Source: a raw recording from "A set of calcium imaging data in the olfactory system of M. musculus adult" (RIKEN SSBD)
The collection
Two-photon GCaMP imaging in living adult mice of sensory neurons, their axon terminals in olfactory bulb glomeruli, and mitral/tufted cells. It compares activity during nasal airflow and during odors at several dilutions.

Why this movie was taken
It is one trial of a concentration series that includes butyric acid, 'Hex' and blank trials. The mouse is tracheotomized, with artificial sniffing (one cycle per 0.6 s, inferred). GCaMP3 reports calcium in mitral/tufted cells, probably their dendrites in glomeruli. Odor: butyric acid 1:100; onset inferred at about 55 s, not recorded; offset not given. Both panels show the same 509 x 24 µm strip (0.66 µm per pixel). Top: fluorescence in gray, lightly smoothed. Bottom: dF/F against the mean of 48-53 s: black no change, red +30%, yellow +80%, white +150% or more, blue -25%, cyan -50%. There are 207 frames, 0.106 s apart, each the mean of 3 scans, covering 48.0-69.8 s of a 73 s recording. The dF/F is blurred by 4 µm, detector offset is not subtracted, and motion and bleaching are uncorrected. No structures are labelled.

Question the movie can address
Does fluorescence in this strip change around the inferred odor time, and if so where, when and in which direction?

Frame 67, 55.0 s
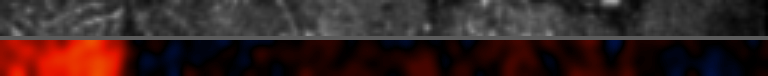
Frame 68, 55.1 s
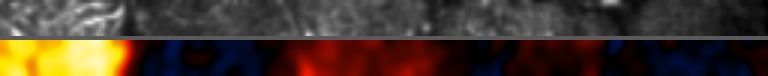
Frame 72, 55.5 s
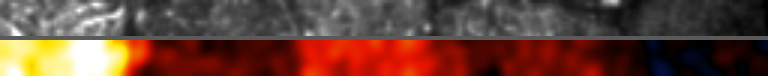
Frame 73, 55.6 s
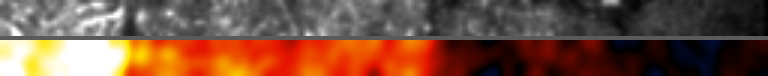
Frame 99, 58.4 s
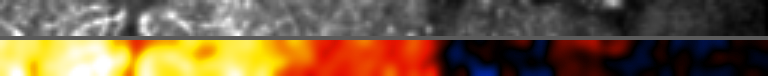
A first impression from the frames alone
Odor may advance the end glomerulus within the sniff, and the advance reverses afterwards. Seen in frames, as measured in the notes: the two territories peak together before odor, the end glomerulus leads by roughly a quarter-second during odor, and after odor its pulses come about 0.2 s later and match the patch again. Inference: the simplest reading is that the end glomerulus moved earlier and then returned, so the lateral inhibition of the patch proposed in note 8 is not needed. Established knowledge: strong odor drive can shift mitral/tufted activity earlier in the sniff. The late drive therefore has the timing of the pre-odor airflow rhythm. That raises the idea that the persistent response is airflow input amplified in sensitized receptor neurons or dendrites, not a weaker version of the odor response.

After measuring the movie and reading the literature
The patch changed rhythm, not the end glomerulus
In this one strong-odor trial a neighbouring patch, not the strongly responding end glomerulus, moved by about half an air-flow cycle when the odor came on; after the odor the end glomerulus also moved by half a cycle, away from its starting timing instead of back to it.

The test that would settle this, phase against the recorded pump signal on unaveraged scans, cannot be run: neither is archived. I used a clock inferred from the tissue.

Each glomerular territory pulses with the artificial sniff at about 1.67 Hz, even without odor. The first reader compared two territories and saw their relative timing change at odor onset and change back. That is correct: the end glomerulus trails the patch by 61 ms, then leads by 241 ms, then trails by 38 ms. A relative lag cannot say which one moved.

In the blank, three territories hold one phase for 22 s at 1.671-1.6725 Hz. On that clock they wander by at most 13 ms, and injected shifts are recovered. In the main movie, the end glomerulus stays put at odor onset (-15 ms; 0 of 8 cycles opposite), while the patch jumps half a cycle (289 ms; 8 of 8) and stays there. After odor the end glomerulus jumps half a cycle (273 ms; 11 of 11), opposite to its resting airflow phase. Two reference territories do not invert (0 of 19 cycles each). Six of six sub-strips of each territory agree, as do other clock and detrending settings. The first reader's refutation criterion is met on this clock.

The late jump of the end glomerulus repeats in 2 of 2 butyric movies and 0 of 3 others (0 of 33 cycles). The patch's jump at butyric onset occurs in only 1 of 2. Before odor the patch is out of step with the end glomerulus in all four other movies, so its starting state here is unusual. A carry-over from an earlier odor is possible; trial order is unknown and the focal position may differ.

Evidence against a simple rule: at 1:8100 the end glomerulus does advance by 76 ms, and two territories strongly driven at 1:100 do not invert afterwards.

The data are averages of three scans (0.106 s), an 8-bit, lightly smoothed, cropped strip. Averaging delays all territories equally and cannot make one jump by half a cycle; the excerpt hides trial order and stimulus timing. A 24 µm single plane cannot exclude focus change, though post-odor lateral oscillation is at most 0.025 px. Changing drive strength in an indicator model shifts the peak by at most about 28 ms.

Known work reports odor-driven advances of about 60 ms (PMC7378796) and inverted mean activity after odor (PMC13066794). The probable source paper could not be opened. What is left is a small result from one mouse: an antiphase after-response in one glomerulus. Rhythmic inhibition and residual odor explain it equally well, and neither was tested.

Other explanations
1. E advanced with strong drive, then returned (the claim). For: the relative lag reverses, and Bua8100 shows a real 76 ms advance of E. Against: no advance in Bua100 (-15 ms; 0 of 8 cycles opposite), and the post-odor phase is opposite to the pre-odor phase in 11 of 11 cycles. About 3%.

2. The late response is airflow input amplified in sensitized cells at its usual phase. Against: late phase 441-502 ms versus 193-217 ms before odor, in 2 of 2 butyric movies. An altered airflow response with a new delay is not excluded. About 5% as proposed.

3. Indicator kinetics or saturation. In a toy model, changing drive at fixed kinetics moves the peak by at most about 28 ms; all settings together span 88-266 ms. It could give Bua8100's small advance only in part; it does not give 273-291 ms. About 3%.

4. Clock slip or reset. G3 and G2 window means stay within 40 ms in the same trial. About 3%.

5. Motion or focus. Post-odor registration oscillates by at most 0.025 px, but during odor by 0.17-0.25 px and before odor by 0.166 px in x. The odor-time figure is compromised by brightening. P's pulses keep one phase from odor to post, when motion is least. About 5%; focus was not testable.

6. Residual butyric acid reaching the nose on the other half-cycle. For: persistence, half-cycle shift, and P's similar jump after Bua8100. Against: G2 and G3, also strongly driven by Bua100, show no jump (0 of 11 cycles each), so it would have to be specific to sensitive glomeruli. About 40% for E's late phase.

7. Rhythmic inhibition of a tonic post-odor response. Same counter-evidence from G2 and G3, unless inhibition is glomerulus-specific. About 40%.

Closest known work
Nearest: PMC7378796 (passages opened). Sniff-locked mouse receptor and mitral/tufted activity; in anesthetized mice excitatory odors advance putative mitral cells from 269 to 207 ms after inhalation, while putative tufted cells barely move (150 to 160 ms). Same: odor changes the phase of an airflow-locked rhythm in some units and not others. Differs: spikes, about 60 ms, during odor only. What may be left as new: the post-odor half-cycle phase of one glomerulus in 2 butyric trials.

PMC13066794 (passages opened): mitral/tufted glomerular imaging; post-odor activity persists and is anticorrelated with the odor response across glomeruli, and affects the next odor. Differs: mean activity, not sniff phase.

PMC11908152 (passages opened): non-monotonic glomerular responses attributed to inhibition between glomeruli. Relevant to P: +139% in Bua8100, -5% in Bua100.

PMC9008203 (passages opened): review; orthonasal signals on inhalation, retronasal on exhalation. Supports the residual-odor rival in principle only.

PMC8578712 (passages opened): inhalation-linked glutamate drive; no post-odor phase result seen. PMC10957668 (opened): no match.

PMC3626767, PMC4208450 (not opened): retronasal glomerular maps.

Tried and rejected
F = 1.667 Hz left a common 30-90 ms drift in the blank; replaced by 1.6715 Hz. The motion script failed once and was rerun. The first kinetics simulation leaked the mean level into the phase and is discarded; a check is used. Region 575-615 was too weak for phase in main and blank. P after Hex has amplitude 0.007-0.014, so its post-odor phase is not interpreted.

AGAINST MY READING: E does advance 76 ms in Bua8100. P does not jump at odor onset in Bua8100. G2 and G3, driven in Bua100, do not invert afterwards (G2 amplitude only 0.012). E is slightly delayed in Hex trials (+32, +42 ms). The clock in Bua100 cannot be fitted independently from one territory (G2 1.6685, G3 1.675 Hz). Cross-trial image registration is poor (correlation -0.02 to 0.41 with Bua100), with displacements of about 3-10 px, so fields and focus are not identical between trials. Advance and delay cannot be told apart for shifts near half a cycle.

